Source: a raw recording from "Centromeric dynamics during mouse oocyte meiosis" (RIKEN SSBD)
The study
A collection of confocal time-lapses of mouse oocytes in meiosis, on SUMO, PIAS ligases, Sgo2, PP2A and centromeric cohesion. Other movies in the collection follow PIAS1, PIAS3 and PIAS4 fusions in the same way.

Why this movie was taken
The file name ties it to Fig. S1A, and it is one of several PIAS2 recordings; it was not chosen for what it shows and may be uneventful. One oocyte expresses mEGFP-PIAS2. Left panel: fluorescence, a maximum projection of 17 planes 1.5 µm apart, so depth is lost. Green is mEGFP-PIAS2; magenta is not named, probably H2B-mCherry (chromosomes). Right panel: transmitted light, middle plane only. 0.166 µm per pixel; each panel is about 43 µm wide. 219 frames about 3.03 min apart, 0 to 660.2 min; the meiotic stage at time 0 is not recorded. No treatment is stated, nor is the mouse strain. Ten frames are missing and black. Whole-field jumps are probably the microscope re-centring. Images are smoothed, gamma 0.8, with one fixed contrast per channel for this movie alone, so a weak channel may show mostly background and brightness cannot be compared between movies. Bleaching is uncorrected.
Question the movie was meant to answer (inferred): where is mEGFP-PIAS2 in the oocyte relative to the magenta signal, and does this change over time?

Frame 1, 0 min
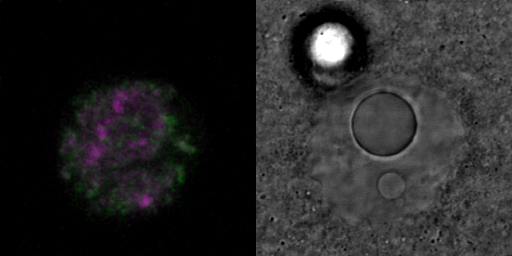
This mouse oocyte is still in prophase of meiosis I, with its nucleus (the germinal vesicle) in place. Transmitted light shows smooth nucleoplasm, about 26 µm across, set in granular cytoplasm and holding an 11 µm nucleolus and a smaller nucleolus-like body. The refractile sphere just outside is probably an oil droplet left by mRNA injection.

Known biology: fully grown oocytes arrest here until CDK1 activation dismantles the envelope, condenses the bivalents and drives spindle assembly, segregation of homologues and polar body extrusion. PIAS2 is a SUMO E3 ligase, which helps transfer SUMO from the E2 enzyme UBC9 to target proteins, including nuclear and chromosomal ones. The movie asks whether tagged PIAS2 stays with chromatin, or concentrates anywhere on it, through these changes.

For now mEGFP-PIAS2 is mainly nuclear: its weak, patchy signal fills the germinal vesicle, with brighter patches near the rim, and falls off in the cytoplasm. The second marker, presumably H2B-mCherry, labels clumps of chromatin, several near the two nucleoli, but no separate bivalents. PIAS2 does not clearly peak on these clumps, and in a projection overlap does not prove binding. The nuclear outline is slightly wavy, which could precede breakdown, but one frame cannot time it.

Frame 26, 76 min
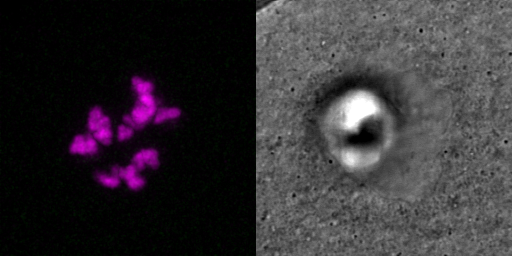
The oocyte leaves prophase arrest, dismantles its nucleus and condenses its chromosomes, probably because CDK1 has become active. At 12 min the nucleoli are still sharp. By 24 min the large one has a softer edge, by 36 min it has shrunk to about 7 µm, and by 51 min it is almost gone. Chromatin meanwhile coils into threads around the nucleoli and nuclear rim by 36 min, then shortens into compact bodies by 51 min, probably bivalents, many touching. Compaction probably explains much of the marker's brightening. After that the clusters mainly rearrange, with no metaphase plate yet, in a granule-poor zone left by the nucleus.

mEGFP-PIAS2 does not leave evenly. From about 27 min the nucleoplasm empties faster than the condensing chromatin, so by 30-36 min PIAS2 outlines the threads and is brightest on one rim clump. A trace remains on chromatin at 42 min; from about 48 min none is clear. Histone bleed-through is not the explanation, because the much brighter chromosomes at 76 min show almost nothing in the PIAS2 channel. Escape of a soluble pool into the far larger cytoplasm, followed by slower loss of a chromatin-associated pool, is the simplest reading; degradation or bleaching could contribute.

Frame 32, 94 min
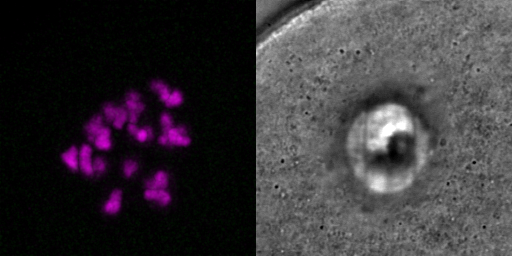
The condensed chromosomes are separating from one another and spreading out, as expected in early prometaphase. The crowded cluster beside the droplet loosens first, from about 82 min, and by 94 min many bodies stand apart, several with the lobed shape of bivalents. The group widens gradually from roughly 19 to 22-23 µm in projection, although rotation of the set could contribute. In other mouse oocytes, microtubules growing around the chromosomes after envelope breakdown push and pull them apart before they form a belt on the young spindle. That probably drives the spreading here, but no tubulin is labelled. The bivalents have not aligned on a plate.

The last faint outline of the old nuclear region fades by about 85 min, and its clear zone becomes hard to distinguish. Cytoplasm probably mixes in, but a focus shift, suggested by the droplet's changed look, could also hide it.

mEGFP-PIAS2 remains undetectable on the bivalents, so spreading brings no visible recruitment. A very faint diffuse signal in its channel is now rising in the cytoplasm and is absent outside the cell, as expected if the dispersed protein is being topped up by translation of the injected mRNA.

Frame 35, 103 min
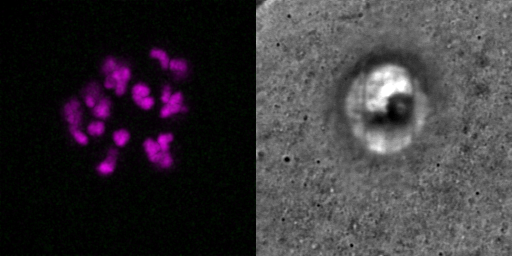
The bivalents stay in early prometaphase, and now rearrange within the group rather than spread it further. The set remains about 21-23 µm across in projection, so the widening seen up to 94 min has levelled off, at least for now. One bivalent in the middle has come clear of the neighbouring cluster by 100 min, and two touching bodies at the edge have begun to part. Two bodies at the opposite edge, side by side at 94 min, now merge into one dimmer patch, which could reflect tilting or a change in depth as easily as contact.

These small, independent reorientations suit bivalents being pushed and pulled by a young, disorganised microtubule array, though neither microtubules nor kinetochores are labelled. Many bodies lie around a sparser middle, but it is too early to call this a prometaphase belt.

The chromosomes, droplet and cell edge shift together, so this is not migration toward the cortex. mEGFP-PIAS2 remains undetectable on the bivalents.

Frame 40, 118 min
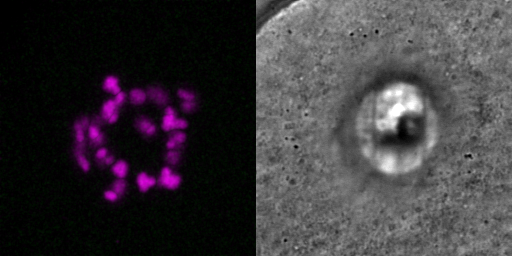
The bivalents are clearing the middle of the group and collecting around it, strengthening the case, still tentative at 103 min, for an early prometaphase belt. The central pair separates by 106 min, and one member joins the rim. The cluster nearest the cell edge stretches and splits by about 112 min, while the crowded group opposite opens into bodies strung along the rim by 115 min. By 118 min most bivalents surround a gap about 9-10 µm across, although the set remains about 21 µm wide, so they have redistributed rather than spread.

In other mouse oocytes, a microtubule ball forms centrally and chromosomes move around its surface into a belt. Such a ball probably fills this dark centre, but no tubulin is labelled. The ring remains incomplete: an outer arc persists, and one bivalent overlies the gap, perhaps above or below it. Nothing resembles a metaphase plate.

mEGFP-PIAS2 remains undetectable on the bivalents during this reorganisation.

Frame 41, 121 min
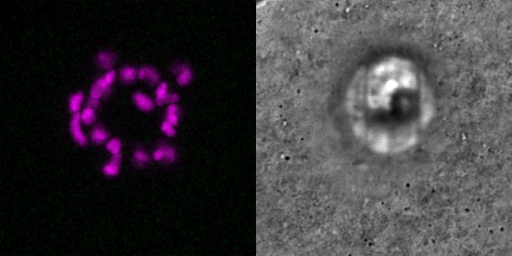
The bivalents hold their incomplete ring over this single 3 min interval, so the early prometaphase belt interpretation gains some persistence but no further alignment. The dark centre is still about 10 µm across and the whole set about 21 µm wide. Chromosomes, droplet and cell edge all shift together by about 4 µm, probably because the microscope re-centred, so the oocyte is not moving its chromosomes through the cytoplasm.

Within the ring, movements are small. The bivalent overlying the gap shifts slightly toward the nearby rim relative to its neighbours, possibly starting to join it, but one frame cannot establish a direction. An upper body now stands clearer of the rim and dims, while the outer arc sharpens and brightens. Opposite brightness changes on different bivalents suggest tilting or altered depth sampling, not condensation or a change in histone content.

mEGFP-PIAS2 remains undetectable on the bivalents and in the chromosome-free centre.

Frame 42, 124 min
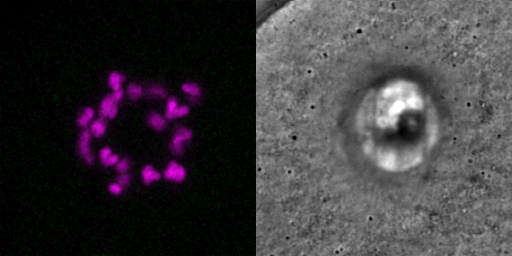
The bivalents keep their incomplete ring, so the early prometaphase belt persists without closing or flattening into a plate. The dark centre is still about 10 µm across and the set about 21 µm wide. Chromosomes, droplet and cell edge again shift together, by about 3-4 µm, which is probably stage re-centring rather than migration.

The upper body and the outer arc reverse their brightness changes of 3 min earlier, while the central bivalent dims and two bivalents along the rim opposite the upper body brighten and sharpen. Different cytoplasmic granules also come into focus, so a change in sampled depth probably explains much of this, although tilting could add to it. Several bivalents now show clear V-, heart- or three-lobed outlines, as expected for homologues joined by chiasmata and seen from different angles.

The central bivalent gets no closer to its nearest rim neighbour, so its suggested move to join the ring is not supported. mEGFP-PIAS2 remains undetectable on the bivalents.

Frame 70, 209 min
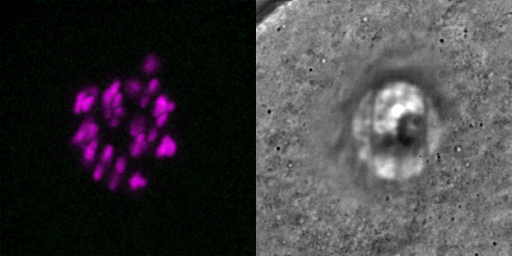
The bivalents leave their ring and line up along a common axis, as expected when a spindle becomes bipolar and pulls homologous kinetochores toward opposite poles. From 139 min they cross the empty centre; by 157-167 min many are elongated and parallel, most uniformly at about 193-203 min. Such stretching suggests tension held by chiasmata, though kinetochores and microtubules are unlabelled. A smooth, faintly streaked zone excluding granules around the chromosomes and droplet could be the spindle.

Alignment is incomplete: the main group has tightened only to about 17-19 µm. By 209 min the parallel order slackens a little, and one dim bivalent stands apart. Spindle turning or unstable attachments could explain this, and there is still no metaphase plate.

The earlier dark centre largely coincided with the droplet's footprint, so the droplet, not only a microtubule ball, may have kept it empty; bivalents now overlie that footprint, presumably at another depth. mEGFP-PIAS2 remains undetectable on these stretched bivalents, although its diffuse cytoplasmic signal keeps rising, so the lack of chromosomal signal is not simply a lack of protein.

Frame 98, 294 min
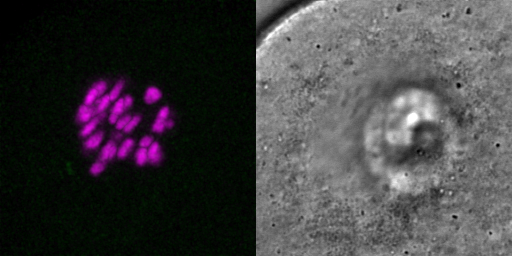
The bivalents keep the shared orientation that slackened slightly around 209 min and pack more closely, as expected when more homologue pairs attach to opposite poles of a bipolar spindle. The stray bivalent no longer stands apart by 224 min. Most bodies are strongly parallel around 230-239 min, a little less so to about 266 min, and parallel again by 279 min, when the gaps between them narrow. At 294 min the set is about 16 µm across and densest beside the droplet. Streaks in the granule-poor zone run parallel to the bivalents, which strengthens the case for a spindle, although microtubules are unlabelled.

Congression remains unfinished: three compact groups stay apart over the droplet, perhaps because it obstructs them, and no metaphase plate has formed.

mEGFP-PIAS2 is still undetectable on the bivalents. From about 267 min a very faint patch in its channel persists about 3-4 µm beyond one end of the set, roughly along the bivalents' axis. It could be PIAS2 near a spindle pole, but an aggregate or autofluorescence is equally possible.

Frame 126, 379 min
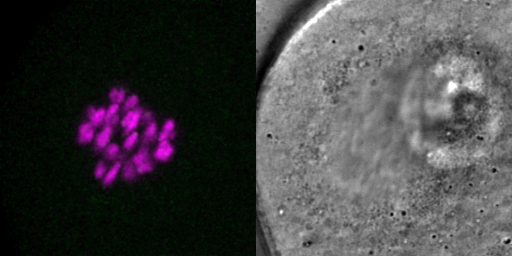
The bivalents stay in a prolonged prometaphase, or are seen on a tilted spindle: they remain roughly parallel but do not gather onto a visible plate. Their shared orientation fluctuates, loosest around 311-321 min, without being lost, while the set stays about 16-17 µm across, with several bodies spread along the axis. Attachments still being corrected or spindle tilting could each explain this.

The chromosomes and droplet move apart, their centres going from about 4-5 to 12-13 µm, mostly along the bivalents' axis. The streaked, granule-poor zone now lies beneath most of the set, which supports a spindle free of the droplet. Without tighter congression, the droplet was probably not the main obstacle. More cortex enters the view while the chromosomes stay centred, so early spindle migration is possible, as is oocyte rotation.

The faint mEGFP-PIAS2-channel patch flickers but persists, usually 2-4 µm beyond the same end of the set, and follows the bivalents' axis as it turns. That favours material held near one spindle pole, although no pole is labelled and autofluorescence is not excluded. From about 306 min a few pale specks recur on bivalents, reaching about nine at 379 min. Each one flickers, but together they suggest the start of weak chromosomal recruitment.

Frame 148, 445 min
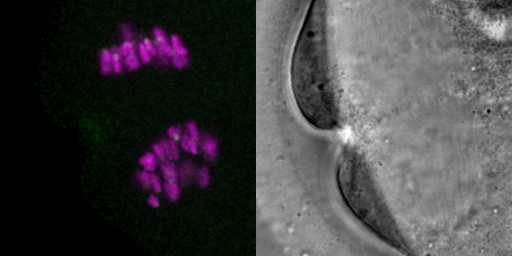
The oocyte ends its long prometaphase and enters anaphase I, separating its homologues. Bivalents stretch into parallel rods by 412 min and form a band 15 µm wide by 424 min, the nearest approach to a metaphase plate so far. The streaked zone is now a clear barrel about 30 µm long, firmly supporting a bipolar spindle. Between 439 and 442 min the set splits into two, about 19 µm apart by 445 min; APC/C-driven separase presumably cleaved arm cohesin, releasing the chiasmata.

The spindle lies nearly parallel to the cortex. Within about 6 min of the split, the surface nearest the spindle folds inward between the two sets, probably a cleavage furrow, flanked by two granule-poor bulges, perhaps blebs or chromatin-induced protrusions. In other mouse oocytes such non-perpendicular spindles furrow early and only at the nearby cortex [PMC6168559]. No polar body has separated.

mEGFP-PIAS2 specks now recur on the bivalents in every frame, rising from about ten at 385 min to about eighteen at 433 min, several at pole-facing ends and then along the poleward side of one anaphase set. This favours weak enrichment near centromeres, which lie terminally in mouse chromosomes. The patch beyond the spindle end is not detected after about 391 min. A diffuse patch coincides with granules at the furrow, so autofluorescence could explain it.

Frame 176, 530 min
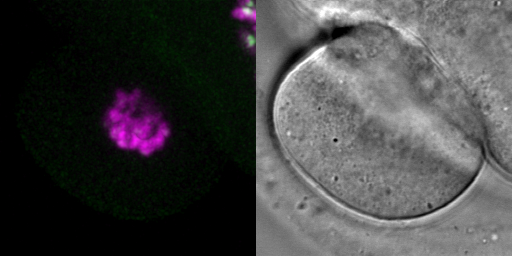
The oocyte completes meiosis I, dividing unequally into itself and an oversized polar body. Homologue sets move from about 19 to 29 µm apart by 460 min as the furrow cuts inward; by 472 min a boundary separates a cell about 40 × 25 µm. An actomyosin ring, though unlabelled, presumably drives this. A spindle parallel to the cortex would explain the large polar body: in other oocytes such spindles cleave almost symmetrically unless one pole migrates outward [PMC6168559].

The polar-body chromosomes pack into a band about 11 µm long by 488 min, then look rounder and looser from 524 min, as if turned face-on or rearranging. They remain condensed and form no visible nucleus, as in the usual passage to meiosis II without interphase.

mEGFP-PIAS2 foci roughly double in brightness on both sets between 445 and 454-460 min, so anaphase brings recruitment rather than mere persistence. On the polar-body set they weaken by 485 min, partly recover by 512-521 min and dim again by 530 min. The oocyte's set, out of view from about 475 min, then re-enters with far brighter foci, while its cytoplasm is also brighter than the polar body's. This strongly supports chromosomal PIAS2, possibly centromeric and now favoured in the oocyte, though the timing of that rise is hidden.

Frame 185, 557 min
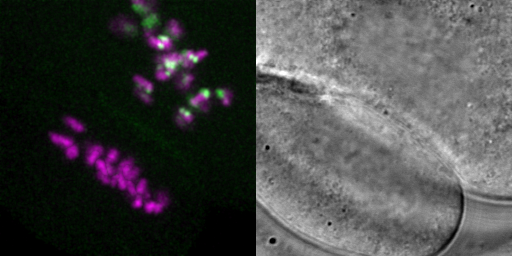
The oocyte enters meiosis II directly, its dyads still condensed and now individually visible. As they come fully into view from 533 min, nearly every dyad carries bright mEGFP-PIAS2, usually at one end or where two rod-like arms meet; at 551 min one such junction shows two adjacent foci. Mouse centromeres are terminal, so sister arms joined there would give this arrangement. The repetition across dyads strongly supports a centromeric or pericentromeric pool over aggregates, although no centromere is labelled. These dyads loosen and disperse by 557 min, suiting prometaphase II, and show no metaphase plate.

The polar-body set loses the dim PIAS2 foci it still carried at 530 min: they fade to background by about 542-545 min while its histone signal holds, so this is loss from the chromosomes rather than poor sampling. Diffuse PIAS2 is also weaker in the polar body's cytoplasm than in the oocyte's, so limited supply could explain the difference; a different regulatory state is the alternative.

The polar-body chromosomes change from a disc about 11-12 µm across to a band about 18 µm long by 545-548 min and 23 µm by 557 min, with rods separating at one end. Turning edge-on contributes, but the lengthening suggests genuine spreading, possibly on a small spindle in the streaked, granule-poor zone.

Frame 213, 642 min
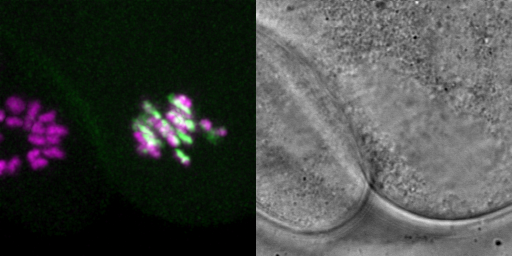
The oocyte's dyads gather into a loose, plate-like group, probably approaching metaphase II on a bipolar spindle. By 584 min many point the same way. By 600 min the scattered set has contracted from roughly 20 to 14-15 µm, and later it mainly rearranges. It now crosses the middle of a smooth, elongated, granule-poor zone, presumably the spindle, lying parallel to the polar-body boundary. One or two dyads remain off the plate, so alignment is incomplete.

mEGFP-PIAS2 stays on the dyads, and its foci, paired at 584-600 min, include clear streaks along the presumed spindle axis by 615-642 min. Sister kinetochores pulled toward opposite poles would stretch pericentromeric chromatin this way, strengthening the centromeric reading, although kinetochores are unlabelled.

The polar-body chromosomes still lack detectable PIAS2. They split into separate groups by 584 min and partly encircle an empty centre by 642 min, without aligning; the band at 557 min may therefore partly have been a ring seen edge-on.

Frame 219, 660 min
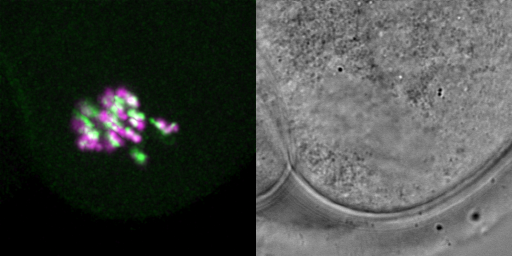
The oocyte's dyads remain in an imperfect plate on the presumed meiosis II spindle, and sister chromatids do not separate. Chromosomes are still moving: one dyad juts from the polar-body side of the group at 648-651 min, linked to it by a thin mEGFP-PIAS2 streak, and is back against it by 654 min. Microtubules pulling one kinetochore and then correcting probably explain this. Two dyads stay off the plate toward the same pole, so this resembles late prometaphase II more than a settled metaphase II arrest.

mEGFP-PIAS2 stays on the dyads, its streaks still mostly along the spindle axis, as expected for stretched pericentromeric chromatin. By 657-660 min one outlying dyad shows a bright PIAS2 focus with little histone signal; it may be tilted or partly outside the imaged depth.

The polar-body chromosomes lack detectable PIAS2 until they leave view. Over the whole movie, PIAS2 goes from nuclear, through a brief association with condensing chromatin, to undetectable on bivalents; weak foci then appear in late meiosis I, brighten on both sets at anaphase and become strong and probably centromeric in the oocyte's meiosis II. Its diffuse cytoplasmic signal climbs steadily after nuclear breakdown, so continued translation of the injected mRNA probably contributes to the later rise.

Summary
A fully grown mouse oocyte leaves prophase arrest, presumably driven by CDK1, and passes from meiosis I into meiosis II without an interphase; this movie covers meiosis I and part of meiosis II. The germinal vesicle breaks down between about 24 and 51 min as chromatin condenses into bivalents. These spread, form an incomplete ring by 118 min, then become roughly parallel from 157-167 min, as expected on a bipolar spindle. Their order slackens at times (209 min, 311-321 min) but is not lost; prometaphase I looks long, although a tilted spindle could hide a plate. A loose plate is visible by 424 min, and homologues separate between 439 and 442 min on a spindle nearly parallel to the cortex. A furrow, visible by 445 min, cuts off an oversized polar body by 472 min. The oocyte's dyads stay condensed and gather into an imperfect plate from about 600 min; sister chromatids have not separated by 660 min.

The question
The movie answers much of it. At 0 min mEGFP-PIAS2 fills the nucleus without clearly peaking on chromatin. As the nucleus fails (30-42 min) it lingers on condensing chromatin after the nucleoplasm empties, then is undetectable on bivalents from about 48 min. A few flickering specks appear from about 306 min and recur in every frame from about 379 min, several at pole-facing ends. They roughly double in brightness on both anaphase sets (445-460 min), so recruitment starts in meiosis I. From 530 min far brighter foci mark the oocyte's dyads, at their ends or arm junctions, then stretch along the presumed spindle axis. Localisation therefore clearly changes, to a probably centromeric or pericentromeric site. A second PIAS2 oocyte shows similar foci on bivalents and anaphase chromosomes, whereas a PIAS4 oocyte shows a more even chromosomal signal in meiosis II. No centromere marker confirms the site, projection loses depth, and the oocyte's set was out of view from about 475 to 530 min. Diffuse cytoplasmic signal climbs steadily from about 60 min, so continued mRNA translation probably explains part of the rise.

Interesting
1. Both chromosome sets carry PIAS2 foci at anaphase, but only the oocyte's keeps them: the polar body's weaken by 485 min, partly recover by 512-521 min and vanish by about 545 min. Diffuse PIAS2 is also weaker in the polar body, so supply may limit binding; a different cell state is the alternative. The difference is fairly certain, its cause is not. Measure PIAS2 concentration and SUMO in both cells, with a centromere marker and in several oocytes.

2. The polar body is about 40 × 25 µm. A spindle parallel to the cortex probably caused this: in other oocytes such spindles cleave almost symmetrically unless a pole migrates outward [PMC6168559]. The droplet, injection or PIAS2 overexpression might contribute. Compare spindle position using labelled tubulin and actin in uninjected, mEGFP-injected and PIAS2-injected oocytes.

3. PIAS2 foci become axial streaks (615-660 min), and one thin streak links an outlying dyad to the plate at 648-651 min. PIAS2 may coat pericentromeric chromatin stretched between sister kinetochores; confidence is moderate. Label kinetochores and Sgo2, then see whether brief nocodazole treatment shortens the streaks.

